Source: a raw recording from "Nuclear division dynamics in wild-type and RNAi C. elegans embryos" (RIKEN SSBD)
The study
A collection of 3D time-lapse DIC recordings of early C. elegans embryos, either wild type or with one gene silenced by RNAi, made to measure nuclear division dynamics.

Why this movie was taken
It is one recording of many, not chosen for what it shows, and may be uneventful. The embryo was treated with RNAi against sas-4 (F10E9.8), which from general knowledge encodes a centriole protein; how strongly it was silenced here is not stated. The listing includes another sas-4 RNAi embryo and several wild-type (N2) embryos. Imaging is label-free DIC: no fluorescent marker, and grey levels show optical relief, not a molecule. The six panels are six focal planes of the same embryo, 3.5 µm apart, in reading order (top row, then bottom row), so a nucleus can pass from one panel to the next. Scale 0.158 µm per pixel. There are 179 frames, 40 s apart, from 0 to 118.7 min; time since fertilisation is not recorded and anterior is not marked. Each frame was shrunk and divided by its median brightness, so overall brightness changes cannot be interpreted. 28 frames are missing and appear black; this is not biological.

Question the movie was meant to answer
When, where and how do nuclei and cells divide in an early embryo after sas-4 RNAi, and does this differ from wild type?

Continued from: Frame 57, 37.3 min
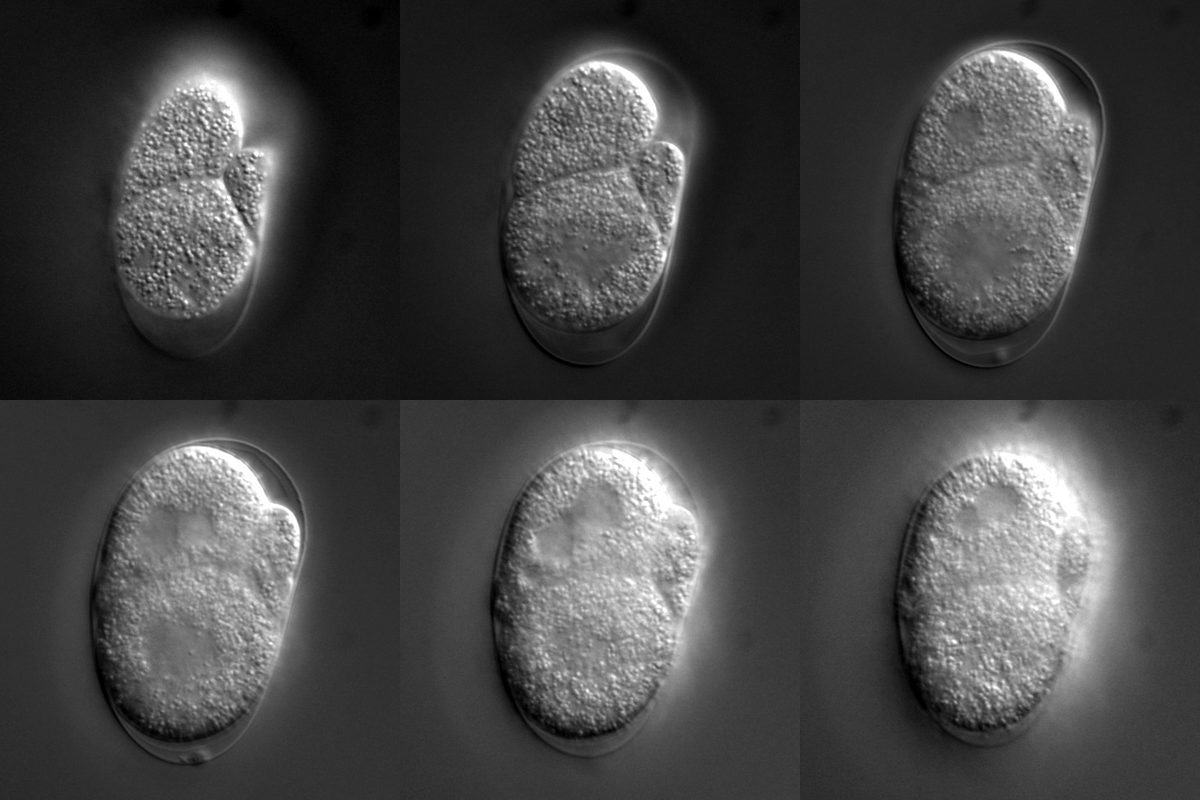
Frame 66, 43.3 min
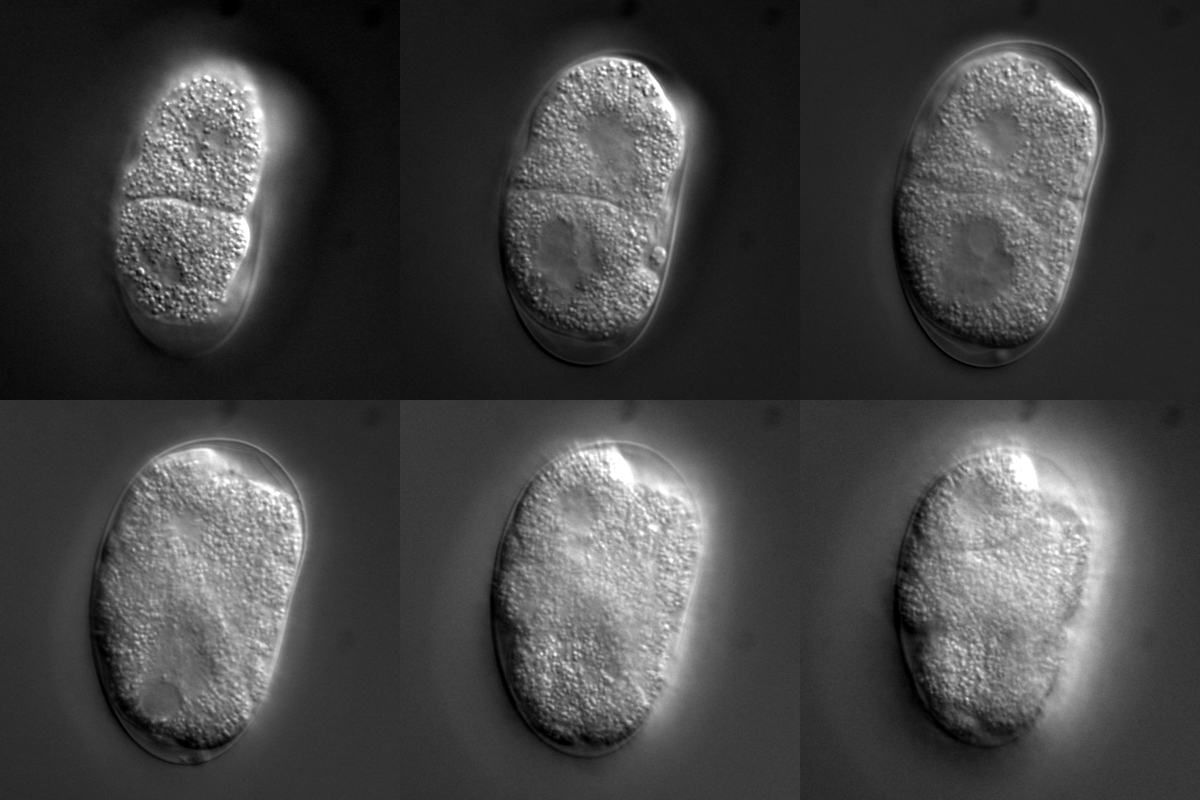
AB is leaving its latest mitosis without separating two daughter nuclei. Through 40.7 min its clear region remained a single rounded area without a sharp outline; by 42.0 min it has become scalloped, and by 43.3 min it consists of smooth, lobed patches with a separate small round body near the anterior end. Envelopes are probably closing around unseparated or scattered chromosomes. This mitosis lasted about nine minutes, clearly longer than AB's previous one. A small surface bleb and notches in the deepest plane suggest that cortical contraction is beginning, but no division is visible.

P1's nuclear regions lost their crisp edges at about 39 min, leaving irregular granule-poor areas, so P1 has probably entered another mitosis several minutes after AB. No clear pair of poles is visible in it.

The lateral granular lobe, distinct until 40.7 min, is no longer separate in the outer planes, where P1 now reaches the eggshell. It may have been reabsorbed or displaced deeper. The AB–P1 boundary persists in the outer planes but is unclear at mid-depth, so local fusion cannot be excluded.

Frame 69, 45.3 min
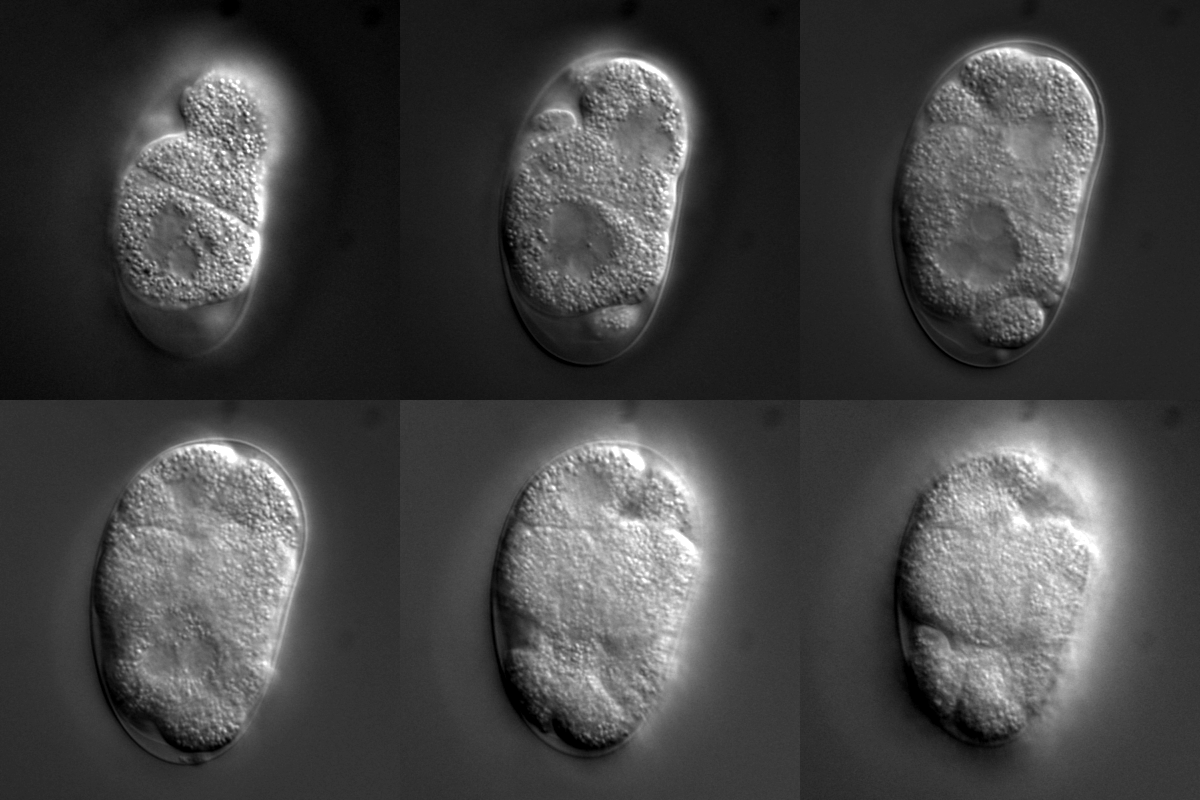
Both cells are contracting their cortices strongly, as cells do on leaving mitosis. P1 starts at about 43.3–44.0 min with an indentation in its deeper planes; by 44.7 min a cleft also enters from the opposite side near the outermost plane, and by 45.3 min it partly separates a posterior lobe from a middle lobe beside AB. This supports P1 having entered mitosis at about 39 min and now attempting cytokinesis. Its clear regions lie in the posterior lobe and toward one flank, with none obvious in the middle lobe, so the furrow may be cutting off cytoplasm without chromosomes. Whether it will complete is unknown.

AB expands a small surface bleb into a granule-filled lobe that moves to its anterior end, while its deeper surface folds. Its large clear region stays in one place, but its scalloped edge is sharpening and a faint line crosses it. Contraction is therefore following mitotic exit without chromosome separation, as in its previous cycle.

A line in the deepest plane still bounds a lateral lobe beside P1, so that lobe was not simply reabsorbed. The AB–P1 boundary tilts but persists in the outer planes, arguing against wholesale fusion.

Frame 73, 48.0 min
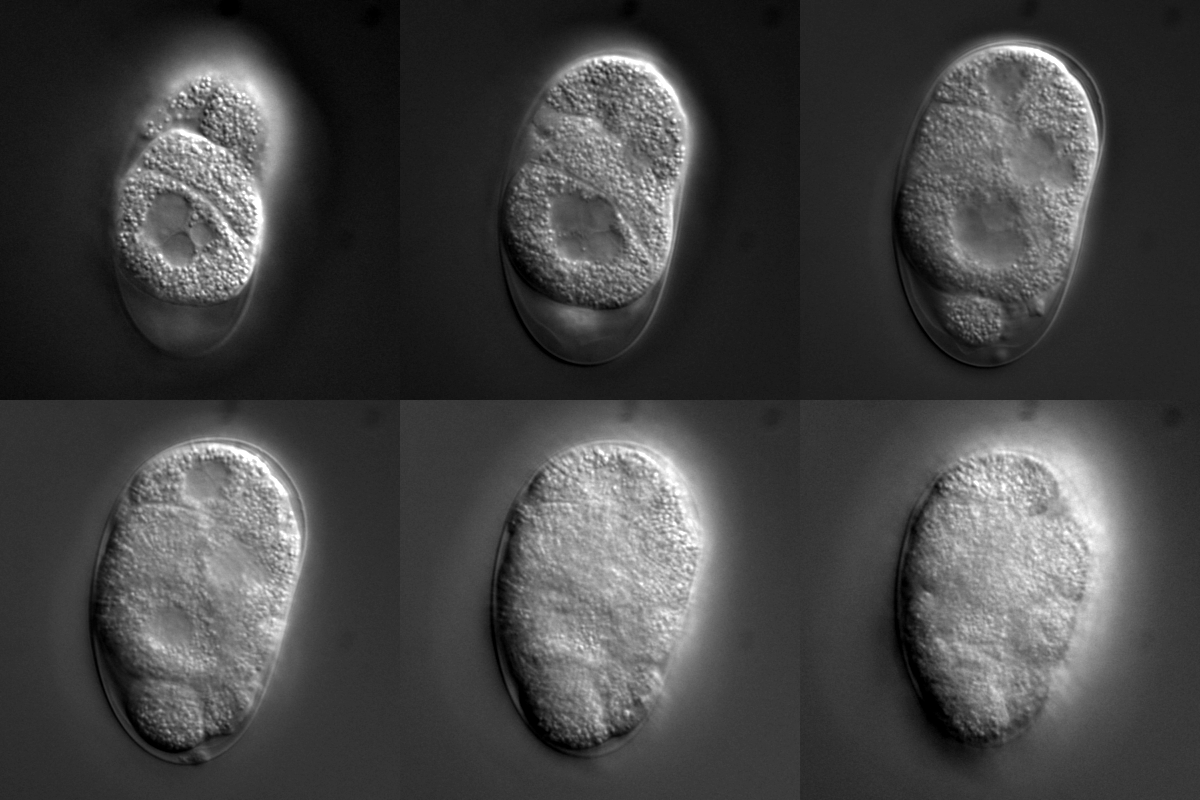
AB has rebuilt its nuclear material without splitting it. Its clear region, scalloped at 45.3 min, gains crisp edges and thin internal partitions by 48.0 min in the outer planes. Several closely packed nuclear lobes, probably micronuclei, would form this way if envelopes closed around scattered chromosome groups. This strongly favours a second failed, probably monopolar, division in AB. Its first failed mitosis left one smooth nucleus and this longer one a cluster, so its chromosomes were probably more scattered this time. AB's deeper folds have largely smoothed, consistent with cortical relaxation; its granule-filled lobe remains at the anterior end, perhaps still connected deeper down.

P1 is also re-forming nuclei, after a mitosis of about five minutes. From about 46.7 min, at least two smooth patches become clearer, one near the posterior cortex and another along its side. The deep clefts have closed up as P1's posterior lobe spread, yet a line still separates this lobe from the middle lobe in several planes. Either the lobes are pressed together after cytokinesis, or the furrow is regressing; without two poles resolved, the two patches do not prove chromosome segregation.

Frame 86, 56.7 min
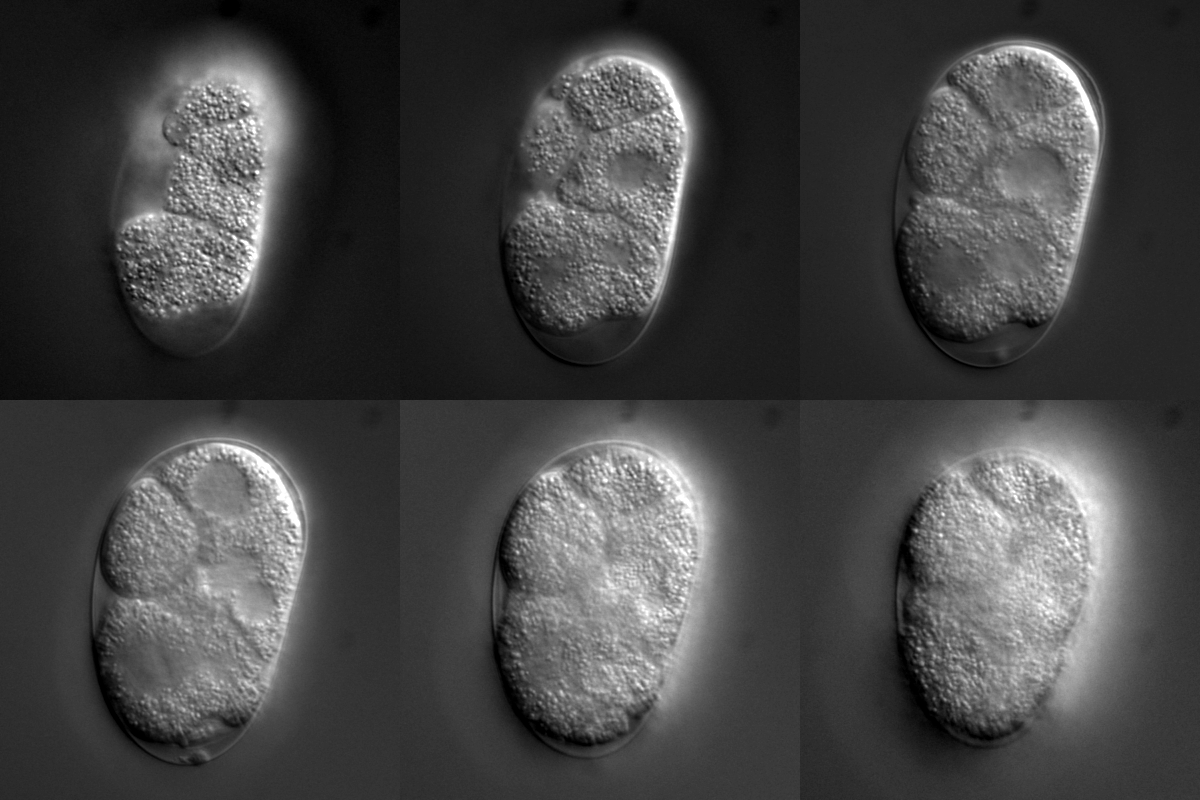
AB has left a short interphase and re-entered mitosis, and may now be starting another cytokinesis. Its partitioned nuclear cluster stayed crisp at 51.3 min, but by 54.0 min it had become a diffuse granule-poor area inside a rounded cell, consistent with envelope breakdown. The anterior granular lobe vanished over the same interval, probably drawn back as AB rounded. By 56.7 min AB has spread again, its anterior surface is notched, and the clear area looks divided into two vague patches side by side. These could be two spindle poles, which partial SAS-4 depletion might allow, or an irregular mass of unseparated chromosomes; no midzone is resolved.

P1 keeps smooth nuclei in its posterior and lateral regions, so AB is ahead again, as in both earlier cycles. The lateral region holds at least two discs, suggesting nuclear material in several pieces. A P1 lobe with no visible nucleus has rounded up between clefts, and other clefts persist or deepen. P1's furrows have therefore not simply regressed, and they may be isolating cytoplasm without chromosomes, though deeper connections remain possible.

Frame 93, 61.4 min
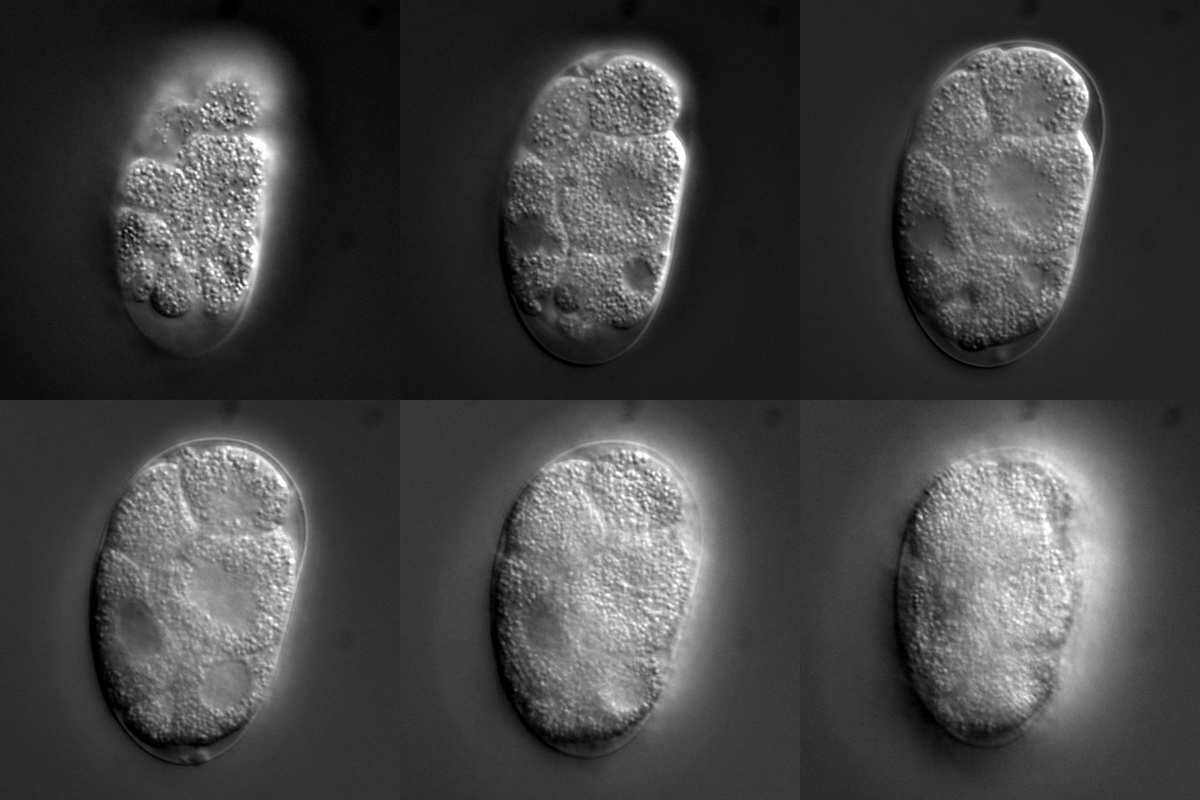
AB has left this mitosis with two well-separated nuclei, its first apparently bipolar division. The two vague patches seen at 56.7 min moved toward opposite flanks and cleared into distinct discs by about 59–60 min, favouring two poles over one unseparated chromosome mass. Partial SAS-4 depletion could allow this if a centriole was eventually duplicated. Scattered chromosomes could also form two nuclei, and equal segregation cannot be judged. Lobes around the nuclei are separated by a cleft in the outermost planes, but deeper planes do not show a complete boundary, so cytokinesis is unproven. Small anterior blebs fit strong cortical contraction.

From about 60 min, P1's posterior and lateral nuclei lose their crisp edges, leaving broad granule-poor areas, so both are probably entering mitosis nearly together. The furrow between their regions has deepened rather than regressed, suggesting separate compartments. A nucleus-containing part of AB now reaches posteriorly along P1's flank, while the P1 lobe lacking a visible nucleus has flattened toward the posterior end.

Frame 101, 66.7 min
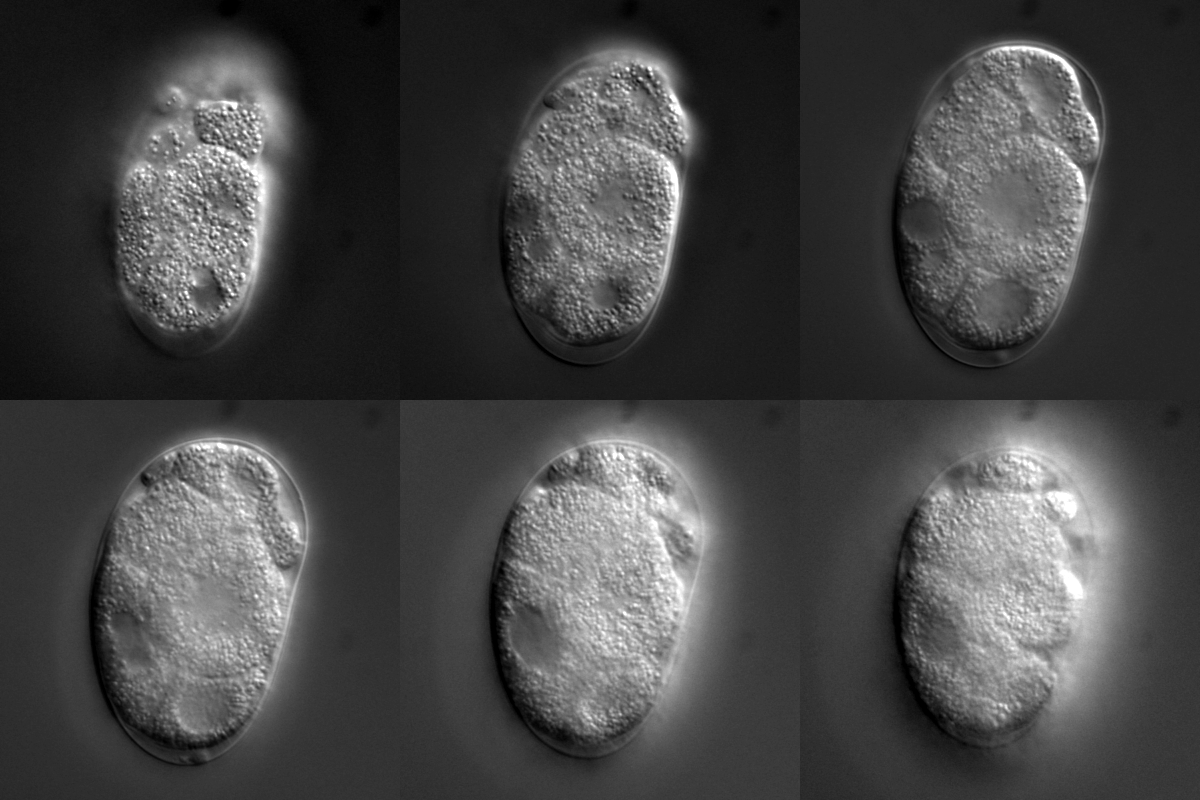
P1's two nuclear regions now differ in their cell-cycle behaviour. The posterior one begins contracting its cortex at about 64.7 min. By 66.7 min its flank is pinched into bulges, and at mid-depth it looks like a thin cap against the eggshell, probably attempting cytokinesis on leaving mitosis. Its granule-poor area stretches without resolving into two nuclei. The lateral region instead becomes domed and keeps a single diffuse clear area, consistent with mitotic rounding and a prolonged, probably monopolar, mitosis.

AB's two nuclear regions stay in interphase, with nuclei becoming larger and rounder. The cleft between their lobes disappears from the outermost plane by about 63.4 min, consistent with furrow regression; a short oblique boundary remains deeper, so partial separation is possible.

The line beside the posterior lobe lacking a visible nucleus, and that between lateral P1 and AB, also fade. My earlier inference of separate compartments is therefore less secure: some furrows may have reopened, although unsynchronised nuclei argue against free cytoplasmic mixing.

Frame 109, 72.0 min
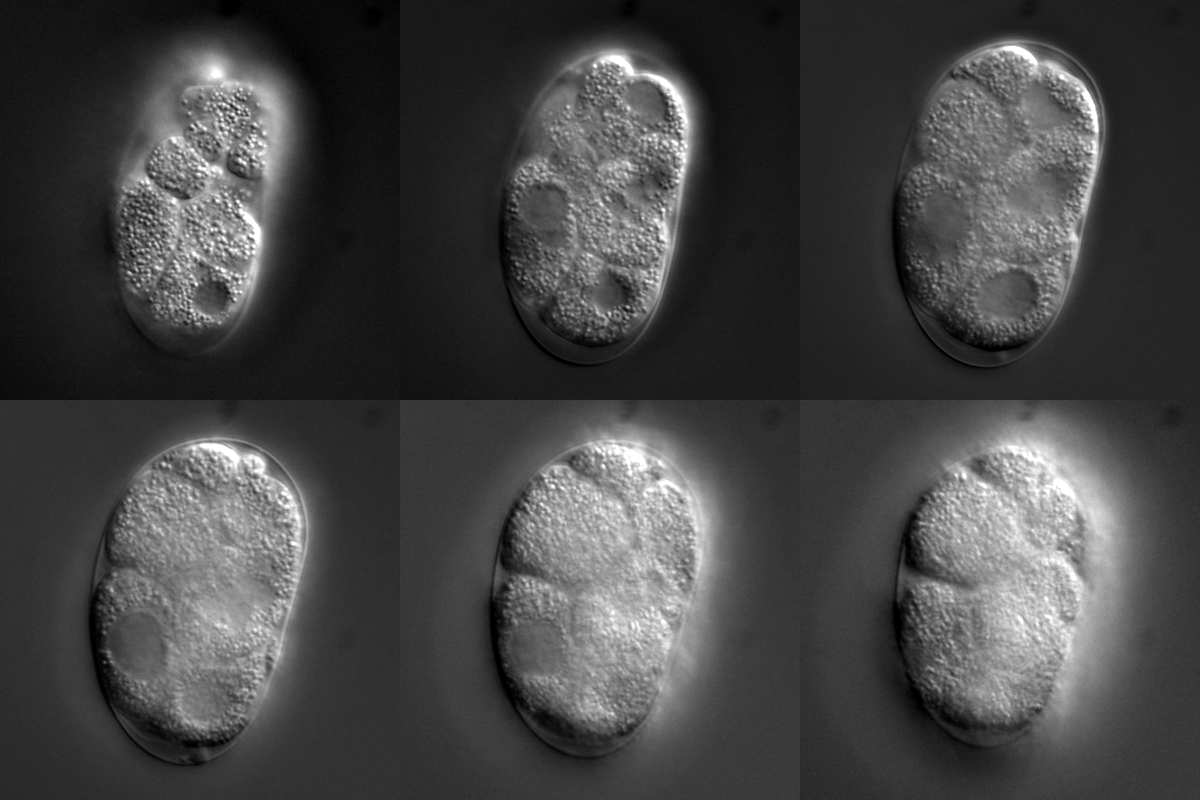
P1's lateral region is now leaving its prolonged mitosis. Its domed outline flattens between about 69.4 and 70.0 min, and by 71.4 min its surface near the outermost plane has broken into lobes and blebs. Its single clear area becomes patches near the flank rather than two separate nuclei, again favouring failed segregation. The posterior region exited first: a smooth disc, probably a re-formed nucleus, clears inside one lobe, while the neighbouring granular lobe at the tip shows none.

The large lobe with no visible nucleus rounds up in deeper planes, and the groove on its anterior side deepens from 69.4 min. Contraction of neighbours may therefore be sharpening its boundary without a local spindle.

AB's nuclei remain in interphase and enlarge. A boundary between their two regions is again visible in the outermost planes, so my inference of furrow regression there now looks doubtful. The more posterior of these regions shows discs at different depths, suggesting a lobed nucleus or several, which weakens the case for a clean bipolar division.

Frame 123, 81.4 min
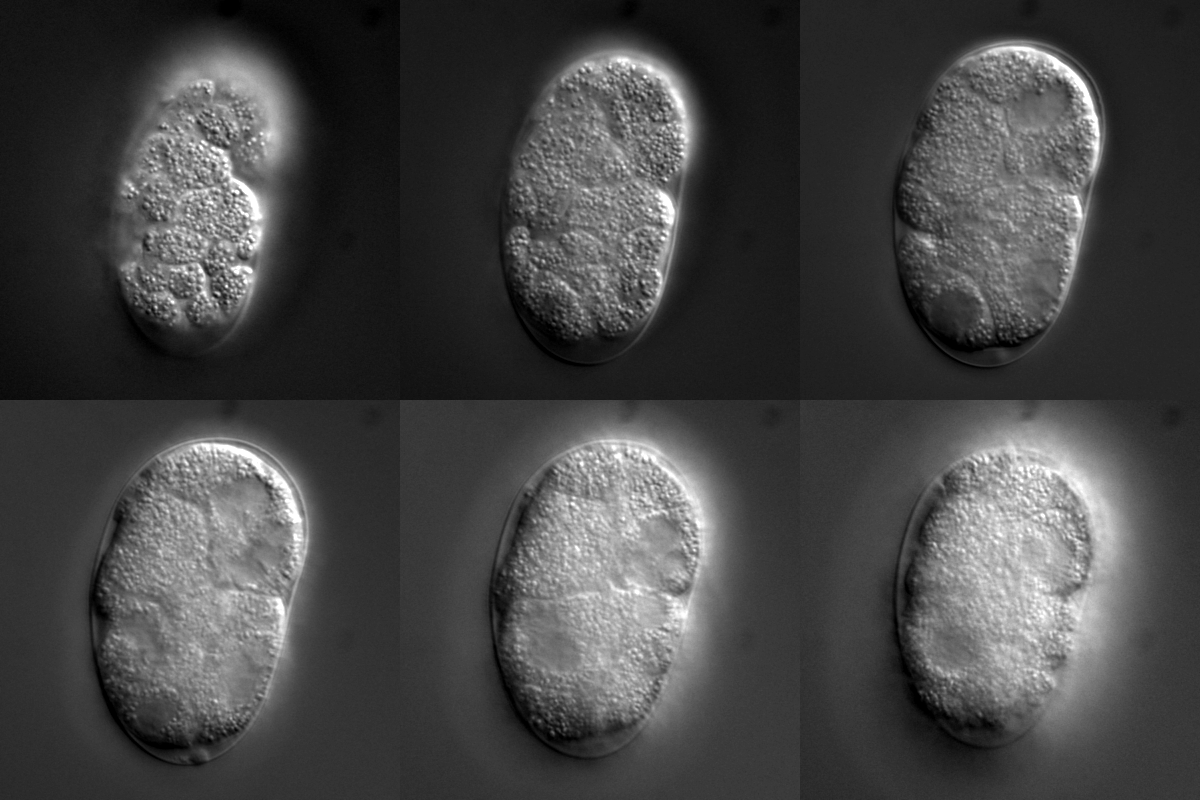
AB's two nuclear regions have gone through mitosis at different times. The more posterior nucleus, on the flank, lost its outline by about 73.4–74 min, while the anterior one stayed crisp, blurring only at about 76.7–78 min. A cleft opened between them as the anterior region rounded up. This asynchrony of about three minutes or more supports separate cytoplasmic compartments. In wild type the two AB daughters divide nearly together, so it also suggests that these regions are not equivalent sisters, perhaps because they received unequal chromosomes or centrioles.

By 78.0 min, blebs and folds along the first region's flank suggest mitotic exit. By 81.4 min, a smooth disc lies in an anterior lobe and another several micrometres deeper. These probably are re-forming nuclei after a mitosis of roughly six minutes, which could mean two working poles; scattered chromosomes remain possible. The anterior region still has diffuse clear patches and is probably in mitosis.

P1's lateral region re-forms small smooth bodies from about 75 min. These give way to a broad, scalloped clear area, consistent with micronuclei growing in interphase. The large lobe with no visible nucleus spreads against the eggshell as its groove relaxes, but its anterior boundary persists.

